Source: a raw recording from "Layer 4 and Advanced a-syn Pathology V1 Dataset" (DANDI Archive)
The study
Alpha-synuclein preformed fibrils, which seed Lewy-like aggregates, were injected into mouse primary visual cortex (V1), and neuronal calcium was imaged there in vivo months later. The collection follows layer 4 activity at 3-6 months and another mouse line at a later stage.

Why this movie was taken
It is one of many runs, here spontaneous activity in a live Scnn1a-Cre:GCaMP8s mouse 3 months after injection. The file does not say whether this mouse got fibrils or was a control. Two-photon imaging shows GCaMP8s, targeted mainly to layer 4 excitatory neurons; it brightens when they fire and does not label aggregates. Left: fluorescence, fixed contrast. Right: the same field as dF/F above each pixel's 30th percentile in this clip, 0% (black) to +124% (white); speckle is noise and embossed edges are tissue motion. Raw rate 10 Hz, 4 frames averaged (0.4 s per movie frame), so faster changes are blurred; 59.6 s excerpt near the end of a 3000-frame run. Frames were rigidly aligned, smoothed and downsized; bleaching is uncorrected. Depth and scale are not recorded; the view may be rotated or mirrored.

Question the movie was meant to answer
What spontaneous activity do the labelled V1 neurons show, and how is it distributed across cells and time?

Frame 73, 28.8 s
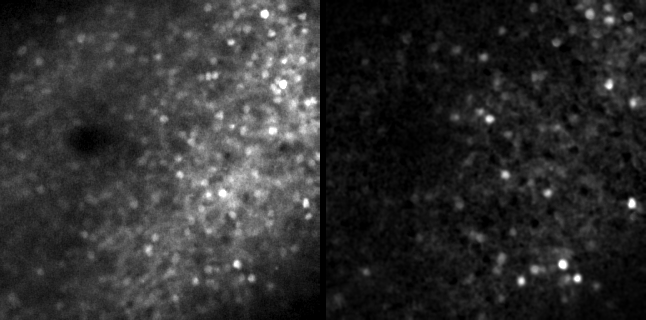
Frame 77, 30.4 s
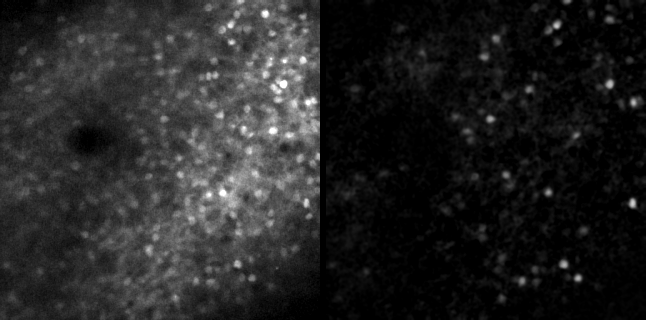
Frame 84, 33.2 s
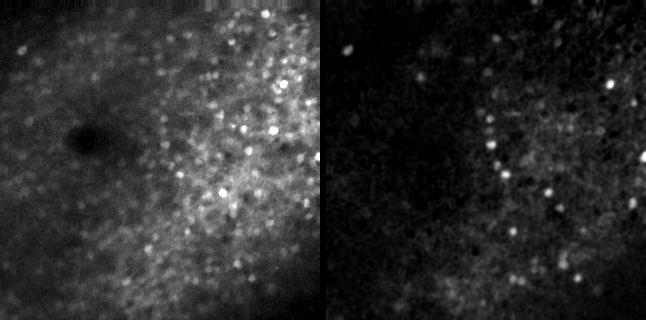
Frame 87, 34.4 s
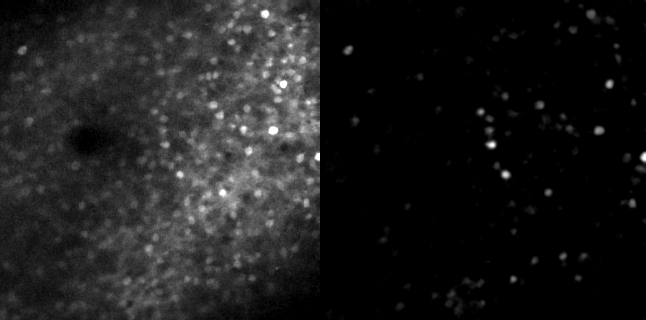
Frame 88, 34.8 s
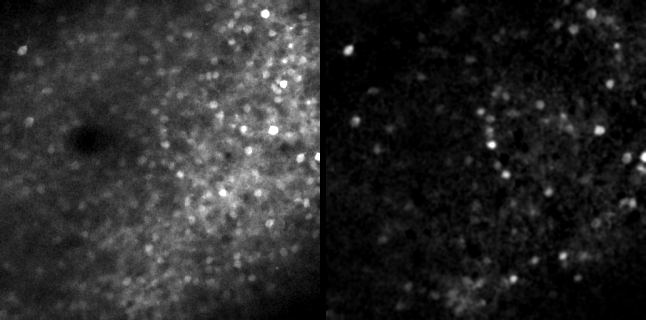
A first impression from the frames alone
Three neurons stay in the active set across lulls that seem to reset the network. Seen: the same three separated somata near the centre are lit at 28.8, 30.4, 32.0, 33.2-34.8 and, more weakly, 36.4 s. Over that time the neuropil peaks, collapses, returns, dips and fades again. The notes describe each bout as having a partly new set, but this subset carries over. Inference: they may receive tonic input, be more excitable or belong to a slower ensemble that bridges field-wide lulls. Slow calcium clearance could mimic part of this, although their relative brightness changes between frames.

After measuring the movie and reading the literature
"Persistent trio" is four cells, differently timed
The three neurons said to stay lit through pauses in brain activity turn out to be at least four cells with different timing, of which one fires again during a pause, and in three recordings no more cells stay lit through such pauses than chance timing gives.

Two limits first. The proposed test, deconvolved traces over all 3000 frames, could not be run on this one-minute averaged excerpt. And one of the three named cells, C, is clipped in the left panel and had to be left out of the population counts.

The claim was that three neurons near the centre stay lit from 28.8 to 36.4 s across field-wide lulls. What is seen is less uniform. A, B and C are lit at 28.8 s. By 33.2 s the prominent upper spot is D, a soma 25 pixels from A that had been silent, while A is fading. Alignment is within 0.64 px, so this is not drift. B falls to 27% of its peak and restarts as the neuropil recovers. C dips and returns in the right panel. A is the exception: it jumps from 0.57 to 1.05 at 31.6 s inside a lull, with little neuropil change, and it alone of 183 cells stays above threshold on all 20 frames. E also rises there.

Is that more than chance? At the reader's six frames 2 of 183 cells are active throughout, A and B, against 1.4 expected from independently timed cells (p 0.40). Over all lulls, 36 of 96 active cells bridge in this movie (expected 49), 34 of 115 in another run of the same mouse (53) and 39 of 90 in another mouse (51). No movie shows an excess. A deficit is significant only in the second, and some deficit is built in, since the neuropil follows the same population. Against my reading, overlap between pairs of frames does exceed chance (7 cells against 3.8), as slow traces would give.

Imaging choices helped make the impression. Stills sample separate transients and join A to D; display clipping flattens C; four-frame averaging blurs short pauses. The 34.4 s lull lasts one frame and is nearly uniform. Image structure falls less than a pure gain change predicts, but a gain or focus part remains possible, and gain correction weakens the drop in upstrokes in two of the three movies.

Mechanism is untested: no spikes, inputs or behaviour were available, and the mouse's treatment is unknown, so nothing bears on alpha-synuclein. The record is silent and no source paper was found. The nearest paper opened, PMC5519560, already describes coherent V1 neuropil with more weakly correlated cells. What remains is one cell refiring in one lull, which is real but no evidence for a bridging group.

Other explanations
1. A slower ensemble or tonic input bridging lulls. For: A refires at 31.6 s; A is the only one of 183 cells above 0.25 on all 20 frames. Against: A and B move differently, D is new, six-frame set is at chance (2 vs 1.4), no excess bridging in three movies. About 0.05.
2. A alone is a cell with long activity, not tied to lulls. For: upstrokes at f44, 48, 53, 73, 80 and elevation for much of 17-36 s. Against: one cell in one minute; its correlation with neuropil is +0.19, not negative. Compatible with the best explanation; about 0.4 as a description of A; cause untested.
3. Slow calcium clearance only. For: fitted decay constants have median 2.5 s, and B decays smoothly. Against: steps of A and E at f80-81 are rises. Explains B and possibly C, not A.
4. Lulls partly gain, light or focus changes. For: near-uniform dips, one of a single frame; correcting by the index weakens the drop in upstrokes in main (ratio 0.44 to 0.74, p 0.067) and in 16239208 (to 0.73; row cut off). Against: image structure falls less than gain predicts; the drop survives in 16238872 (0.42, 0.19). About 0.2 as a material part; it would make the lulls weaker evidence of any reset.
5. Tissue motion swapping cells. Rejected, shifts at most 0.64 px.

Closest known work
Nearest: PMC5519560 (passages opened): V1 neuropil fluctuations coherent over at least 200 um with weaker cell-to-cell correlations. Same: field-wide neuropil with individually timed cells. Differs: noise correlations, gratings, layer 2/3, no lull carry-over. Left as new: nothing I would claim.
PMC8376248 (passages opened): ensembles in spontaneous V1 layer 2/3 activity, core cells kept up to 46 days. Same: recurring subset. Differs: days not seconds, no lull test.
PMC10060165 (passages opened): jGCaMP8s fast rise, slow decay within its series, strong neuropil. Bears on clearance and contamination only.
PMC5766587 (passages opened): slices with firing fluctuating up to tens of seconds. Same: heterogeneous slow firing. Differs: S1 slice, electrodes.
PMC11373856 (passages opened): intrinsic timescales of spontaneous spiking in mouse visual areas; no lull analysis.
PMC8643497 (passages opened): fibril-seeded mice, raised spontaneous activity and synchrony in somatosensory layer 2/3; treatment of our mouse unknown.
PMC11934222 (search abstract only): neurons anticorrelated in rat nonREM sleep; not opened.

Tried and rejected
- Could not be run: 3000-frame shift test and spike deconvolution. The clip holds raw frames 2363-2962, averaged by 4.
- Drift as cause of A to D: rejected.
- C's left-panel trace as tonic firing: rejected, clipped. Clipped cells (47 of 266 ROIs in main, C included) were dropped, so the population test excludes the brightest cells, which could bridge more.
- Bridging test, lulls as index below 0.93, dips close in time merged: no excess at any of 3 thresholds in 3 movies. Carry-over at 4.8 s for 3 lull thresholds and 2 activity thresholds: 17 of 18 differences negative, one +0.002 (16238872, lull 0.96, activity 0.20); about 6 reach p below 0.05, the rest do not. Windows overlap, so p values are rough.
- Partial circularity: lulls are defined from neuropil that follows the same population (84 of 183, 64 of 133 and 73 of 183 cells positively correlated), so fewer active cells in lulls is expected and is not claimed as a finding. Upstroke ratios 0.34, 0.08, 0.31 weaken after gain correction in main and 16239208 (the last row of its output was cut off).
- Positive control: the detector finds the visible onsets of A (f73, f80), B (f70-72, f81-84) and D (f82-86), and the bridging test counts cells in most lulls. No known bridging ensemble was available as control.

